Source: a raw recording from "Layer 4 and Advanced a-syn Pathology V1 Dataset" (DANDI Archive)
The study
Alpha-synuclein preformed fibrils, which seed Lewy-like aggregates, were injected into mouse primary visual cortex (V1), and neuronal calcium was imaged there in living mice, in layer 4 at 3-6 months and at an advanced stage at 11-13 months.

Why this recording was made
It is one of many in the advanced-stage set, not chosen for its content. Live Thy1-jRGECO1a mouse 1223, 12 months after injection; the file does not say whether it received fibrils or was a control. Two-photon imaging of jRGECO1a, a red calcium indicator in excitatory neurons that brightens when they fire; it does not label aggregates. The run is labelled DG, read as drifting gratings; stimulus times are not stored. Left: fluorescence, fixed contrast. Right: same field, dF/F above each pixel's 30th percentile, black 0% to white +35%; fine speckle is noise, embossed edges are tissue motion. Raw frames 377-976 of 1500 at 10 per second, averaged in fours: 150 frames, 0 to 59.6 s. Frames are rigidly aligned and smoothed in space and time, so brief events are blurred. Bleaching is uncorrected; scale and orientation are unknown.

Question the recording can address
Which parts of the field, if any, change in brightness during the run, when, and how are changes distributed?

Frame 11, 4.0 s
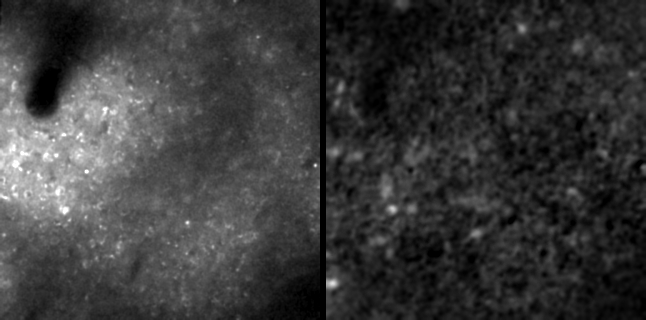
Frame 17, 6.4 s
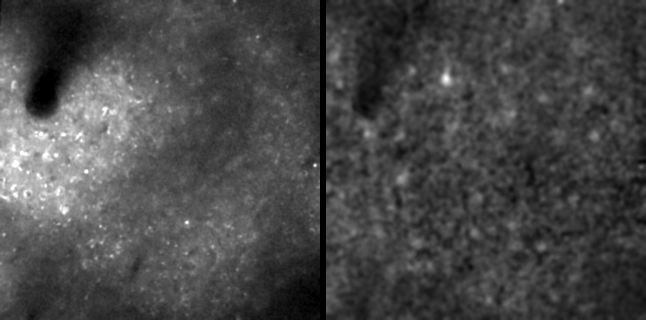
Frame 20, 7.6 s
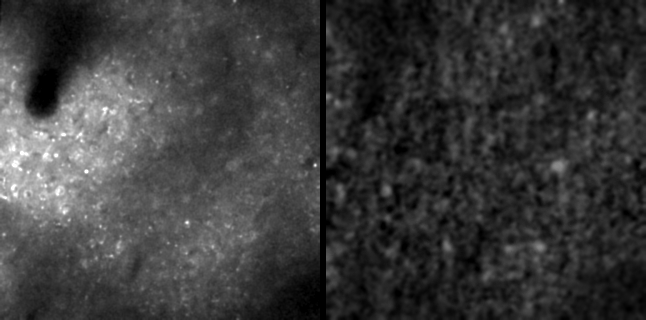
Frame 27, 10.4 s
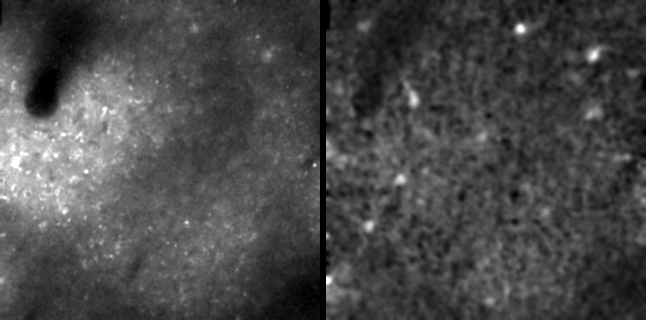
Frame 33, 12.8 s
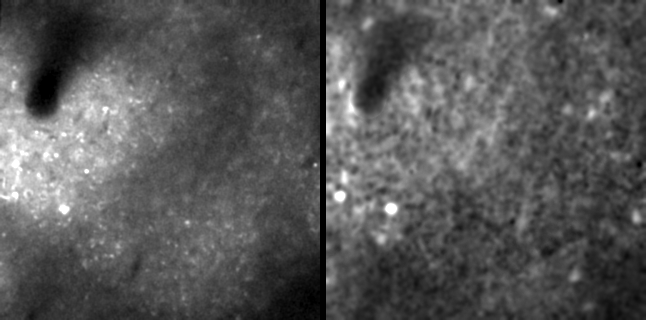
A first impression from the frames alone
Most near-blank dips of the diffuse signal fall at the same phase of a 4 s cycle. Lows reported in the notes or visible in the sheets at about 4.4, 12.0, 16.0, 19.6-20.0, 23.6, 31.6-32.0, 35.6-36.0, 43.6-44.0, 55.6-56.0 and 59.6 s all lie within about 0.4 s of a multiple of 4 s. The lows at 18.4, 29.6, 45.6 and 50.0-51.2 s do not fit as well. The notes treated the dips one by one as neuropil falls or as focus or light loss, and random focus drift should not keep a phase. Inference: neuropil calcium falling between stimuli, stimulus-locked movement or pupil-linked arousal, or monitor light leaking into the detector. Leaked light would add equally to the vessel and the tissue.

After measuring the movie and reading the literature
Visual cortex haze dims every four seconds
In this recording the diffuse glow of a mouse's visual cortex rises and dips by a few percent on a four-second beat, and four of five other runs show the same beat with similar timing from the start of recording, most likely because nerve fibres respond to a repeating on-screen pattern, although the pattern's timing was not stored.

What cannot be tested comes first. Stimulus times are not stored, no run without stimulus was offered, and injection status is unknown. The cause is therefore inferred.

What is seen: the tissue between bright cells dims and brightens as a whole. Nine of 15 clear dips fall within 0.4 s of a multiple of four seconds, against about 30% by chance; six do not, and the clustering of dip times alone is not significant (p=0.07). The folded trace is stronger: 4.2% peak-to-peak outside bright cells, p=0.00075, the two halves agreeing at r=0.92. Of seven periods tried, 4.0 s was strongest, though 5.2 s also passed. The cycle holds only a fifth of the diffuse fluctuation. Late black dips in the right panel owe something to slow dimming.

Four of five other movies pass the same test; rec_16238707 does not (p=0.077), and in rec_16238656 4.4 s fits as well as 4.0 s. Clips start at different raw frames, so timing can be compared on the microscope's clock. Troughs fall at 1.45 to 2.45 s of each 40-frame cycle in six of six runs: p=0.005, p=0.020 without this movie, p=0.030 with one value per mouse. Free-running brain rhythms or drift would not keep that phase; a schedule started with acquisition would. Averaging and smoothing do not produce it from simulated noise, though a faster aliased rhythm cannot be excluded without raw frames.

What changes brightness in this movie? Leaked monitor light would add equally everywhere, but the swing is proportional to local brightness. A gain change would scale the steady puncta, and they do not follow the signal (slope 0.00 +/- 0.12). Residual sideways motion lacks the cycle, yet 25 pooled puncta show a small four-second term, so a minor focus change remains possible. Evoked calcium is the best account, about 75%. This does not extend to every run: in rec_16238495 the swing is largest at a dim left edge and does not scale with brightness, as added light would, and puncta do not settle the gain question there or in rec_16238615.

Grating-driven, coherent neuropil signal in mouse V1 is known (PMC5519560), and this indicator decays fast enough (PMC6181368). The record does not describe the cycle and no source paper was found. The result is ordinary biology; what is left as new is an unrecorded four-second clock recovered from the images. It says nothing about synuclein.

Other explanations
1. Monitor light leak as main cause here: about 4%. Against: proportional map, near-zero intercept. The vessel-core test could not be made because the core is clipped. For a leak elsewhere: in rec_16238495 the swing does not scale with brightness (slope negative) and is largest at the dim left edge, 2.3 units falling to 0.5-0.75, so that run may contain additive stimulus light and is not clean support for calcium. Dropping it leaves the phase alignment (p=0.007).
2. Laser or detector gain: about 2% here. Steady puncta exclude it in the main movie and rec_16238619 (0.02 +/- 0.05) and give slopes near zero in rec_16238656 (-0.13 to -0.20) and rec_16238707 (0.05 to 0.18). Not excluded by this test in rec_16238495 (0.65 +/- 0.26, unstable) or rec_16238615 (no steady puncta).
3. Stimulus-locked movement or focus: about 8%. Residual shifts are clean, but shifts already removed by alignment are not available, and the 25-puncta 4 s term leaves a small focus contribution open.
4. Arousal or pupil change locked to stimuli: about 10%; no behavioural data. It may account for much of the unlocked 80% of variance.
5. Chance: about 1-3%, given the 5 runs without the main movie (p=0.020).

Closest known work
Nearest: PMC5519560 (opened at passages). Mouse V1 neuropil responds strongly, and more reliably than somata, to gratings with fixed blanks; its noise correlations are coherent to at least 200 um. Same: diffuse, coherent, stimulus-timed V1 neuropil signal. Differs: OGB and GCaMP6s, no synuclein model, 0.5-0.6 s gratings with 1.5 s blanks, known stimulus times. What is left as new: only the recovery of an unrecorded 4 s clock in this dataset.
PMC6181368 (opened at passages): Thy1-jRGECO1a V1 somata respond to drifting gratings, half-decay 110-180 ms. Same indicator, promoter and area; differs in using somata in anaesthetised mice without synuclein.
PMC8643497 (opened at passages): cortical imaging after striatal fibril seeding; GCaMP6s, neuropil treated as contamination, no grating passage found in the searched text.
PMC6971207 and PMC7092962: abstracts seen only.

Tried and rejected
The linear spectrum showed no dominant 0.25 Hz line; power is split between 0.25 and 0.5 Hz (1.25% and 1.03%), so folding was used. Dip times alone were mostly not significant across movies. No scan-wide maximum was significant in any single movie (p 0.058 to 0.97). The vessel-core test was rejected because of clipping and replaced by a brightness regression. One registration script failed and was redone. Puncta were chosen for steadiness, which biases slopes towards zero; the added-gain control shows a gain change would still be recovered in a fixed set, not that selection is unbiased. Puncta slopes of -0.40 to -0.72 in rec_16238615 are unreliable (spot SD 18-22%). Border pixels gave no usable record of the removed alignment shifts.
Processing check: autocorrelated noise put through the same 4-frame averaging and 1-2-1 smoothing passed the test at p<0.05 in 2.75% and p<0.01 in 0.5% of 400 runs, so averaging and smoothing do not create the cycle. A faster rhythm aliased by the 0.4 s averaging cannot be excluded without raw frames, but the common timing argues for an experiment-locked source.

